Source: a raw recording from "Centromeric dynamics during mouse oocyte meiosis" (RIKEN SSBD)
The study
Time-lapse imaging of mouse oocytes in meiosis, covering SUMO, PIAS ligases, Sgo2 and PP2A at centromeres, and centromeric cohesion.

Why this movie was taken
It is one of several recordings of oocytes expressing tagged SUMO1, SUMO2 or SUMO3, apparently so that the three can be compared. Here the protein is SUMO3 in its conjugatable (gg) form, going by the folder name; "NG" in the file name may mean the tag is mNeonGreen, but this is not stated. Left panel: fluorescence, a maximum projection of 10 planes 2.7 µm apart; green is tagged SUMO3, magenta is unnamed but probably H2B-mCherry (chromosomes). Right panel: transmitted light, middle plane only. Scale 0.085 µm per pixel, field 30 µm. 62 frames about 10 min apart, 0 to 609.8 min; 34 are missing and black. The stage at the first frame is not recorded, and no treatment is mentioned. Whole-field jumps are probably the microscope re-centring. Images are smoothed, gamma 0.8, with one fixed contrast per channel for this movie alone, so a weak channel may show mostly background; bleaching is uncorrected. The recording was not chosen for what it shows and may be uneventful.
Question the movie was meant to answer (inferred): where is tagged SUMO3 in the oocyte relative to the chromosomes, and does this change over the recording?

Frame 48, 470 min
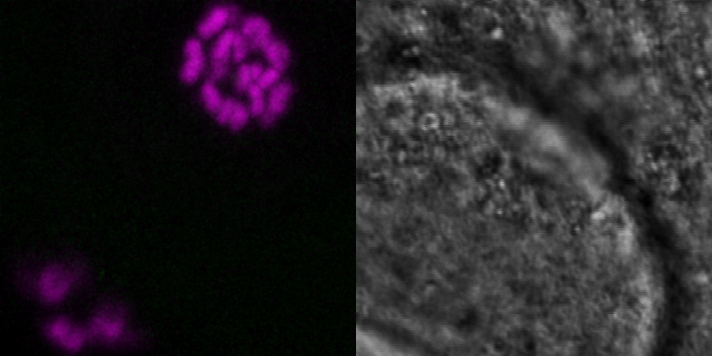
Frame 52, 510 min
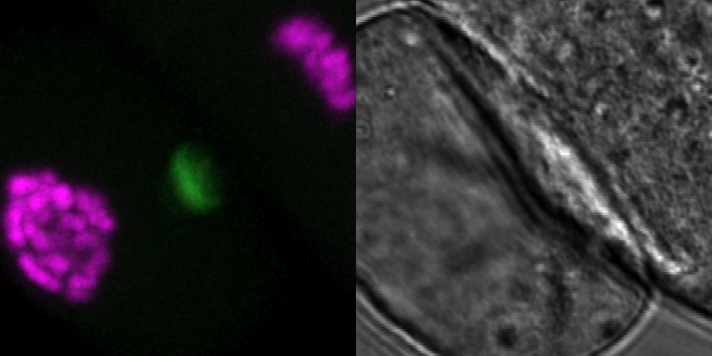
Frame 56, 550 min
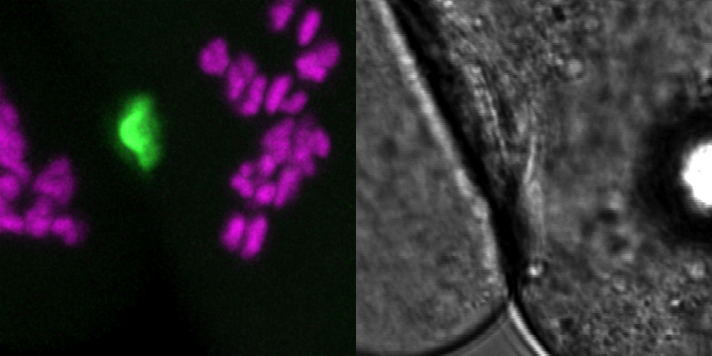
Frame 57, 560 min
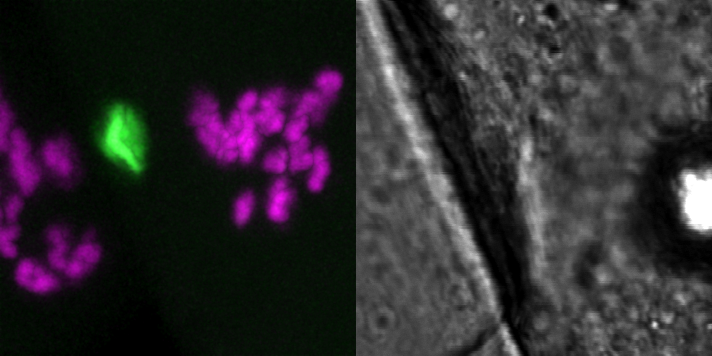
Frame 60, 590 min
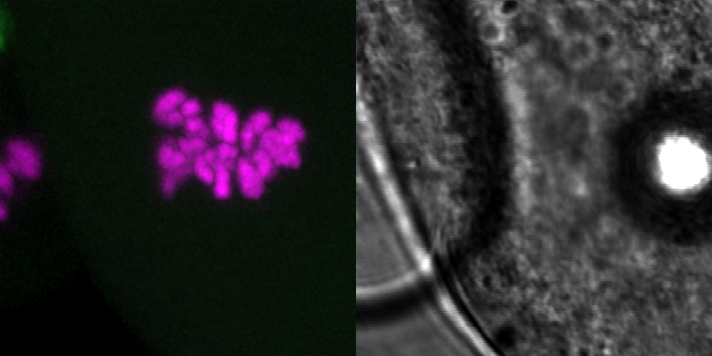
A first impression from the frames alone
Tagged SUMO3 builds up strongly at the probable midbody, after the cell boundary is already visible. Frames: at 470 min a boundary already separates the two chromosome sets and no SUMO3 lies between them. The structure is barely detectable at 480 min, clear at 510 and saturated by 550–560. My notes measured about an eightfold gain from 490 to 510 min while the cytoplasm not quite doubled. It is by far the strongest SUMO3 accumulation in the movie and comes after division, so it does not look like a simple anaphase midzone label. Established: endogenous SUMO-2/3 at anaphase I was reported on chromosomes, not the midzone (PMC11496499). Inference: late conjugation of midbody or abscission proteins, non-covalent binding through SUMO-interacting motifs, or trapping of tagged protein in a dense midbody matrix. Movement into the imaged depth may add to the rise but would not obviously explain continued brightening over 70 min.

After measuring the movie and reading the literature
Tagged SUMO3 collects at the egg's probable midbody
In all three mouse egg cells where the junction with the newly formed polar body could be seen, a fluorescently tagged SUMO3 protein was concentrated in a body at that junction, and in the two filmed from before it appeared, it built up within about an hour after the chromosomes separated.

What could not be tested comes first: there is no midbody marker, tag-only or conjugation-deficient control, endogenous staining, z-stack or abscission marker. Cause and mechanism are therefore open.

What is seen: at the junction between egg and first polar body, tagged SUMO3 gathers in a body in 3 of 3 oocytes where that junction is in view, all expressing SUMO3 (main, L22, L19). Build-up after chromosome separation is seen in the 2 of these with earlier frames. The SUMO1 and SUMO2 movies opened, and SUMO3 L24, do not show the junction, so nothing is claimed about paralogues.

In the main movie the peak over cytoplasm is 1.6 at 470 min (noise 0.57), 4.8 at 480, 16 at 490, 108 at 510 and at least 248 at 550-560, where a quarter or more of the pixels saturate. The gain from 490 to 510 min is 6.7-fold, with cytoplasm up 2.4-fold. Body over cytoplasm goes from about 3.5 to over 30. In L22 no midzone signal is visible as chromosomes separate; the body is faint at frame 54, strong at 57 and saturated at 61.

Against a wider reading: the 470 min negative is one frame with one chromosome set out of focus; a boundary before SUMO3 is seen only there (1 of 3); abscission is not shown. Chromosomal SUMO3 does not behave alike in main and L22. In L19 a separate green spot is brighter than the body at frame 50. The body is also raised in magenta, at a ratio that climbs in main and L22, so trapped H2B is not excluded against bleed-through.

Could processing make it? Maximum projection cannot create a body in the single green channel, but it hides depth, may miss material outside the 24 µm stack, and can stack separate objects at one position. Display saturation caps late values, and gamma exaggerates dim ratios unless undone. Missing frames hide the exact onset. None explains a repeat in three cells.

The place, stage and L22's dome, flat to the egg and convex to the polar body, match the mouse meiotic midbody of PMC10654508. Conjugation or binding to midbody proteins is my leading inference. Local synthesis, since that midbody is translationally active, and non-specific trapping remain live rivals.

SUMO at a late midzone is known in worm embryos (PMC4268692) and for SUMO-1 in vertebrate mitosis; endogenous SUMO-2/3 in mouse anaphase I is chromosomal. What is left as new is tagged SUMO3 at the probable meiotic midbody, with its timing. The likely source, Ding et al. 2018, could not be opened and may already show it.

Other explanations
(1) Local synthesis or retention, about 0.2. For: meiotic midbodies hold poly-A RNA, ribosomal proteins and nascent protein under the cap; cytoplasmic green also rises (median 3 to 19 from about 400 to 610 min). Against: SUMO is small and should diffuse away unless held or sealed in. mRNA injection is itself inferred. (2) Non-specific trapping of tagged protein in a dense or closing compartment, about 0.25. For: no tag control; magenta is raised in the body and its ratio to green climbs in the main movie and L22. Against: in L19 a separate spot of unknown nature has a similar ratio (0.037 against 0.027-0.035), and slopes are lower in dim frames as clipping could cause; this leans to bleed-through without deciding it. (3) Focus or depth alone, less than 0.05: cannot be excluded for frame 48, but frames 49-52 have both chromosome sets in view, signal from 49 to 56 rises about 100-fold against a 2-fold area, and L22 repeats it. (4) Expression rise alone: rejected, since body/cytoplasm rises about tenfold. (5) Debris or autofluorescence: less than 0.03, given the same place and stage in three cells.

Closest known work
Nearest structure: PMC10654508 (passages opened): mouse meiosis I midbody with a cap bulging to the polar body, translation activity and a remnant; no SUMO passage returned. Nearest SUMO result: PMC4268692 (passages opened): C. elegans embryo SUMO at the spindle midzone in late anaphase/telophase, dependent on conjugation; other species, mitosis, earlier structure. PMC11496499 (opened): endogenous mouse SUMO-2/3 at anaphase I on chromosomes only, not midzone; no telophase midbody stage in the passages read. PMC3474960 (review, opened): vertebrate mitotic SUMO-1 at the midzone in anaphase/telophase, SUMO-2/3 at centromeres; Aurora B, Borealin and CENP-E as SUMO-2/3 partners. PMC6679583 (opened): SUMO controls central spindle proteins in worm oocyte anaphase I. PMC4616058 (opened): SENP3 on mouse oocyte spindles. PMC9194678 (opened): SUMO2/3 in mouse oocytes, no midbody passage. PMC5346764 (CENP-E at midbody; abstract only). Left as new: tagged SUMO3 at the probable midbody of mouse meiosis I, with its time course, in three oocytes.

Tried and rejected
Expression-only account. Focus-only account, except that frame 48 alone cannot exclude it. Anaphase midzone label: by eye none in L22 frame 52; the number for that frame (5.0, SD 1.7) fell on chromosomes (high red) and is not a clean midzone reading. Trapped H2B against bleed-through: undecided, slope not constant. Paralogue comparison: no informative SUMO1 or SUMO2 movie. Cap orientation in main and L19: unclear. L19 time course: not measured.

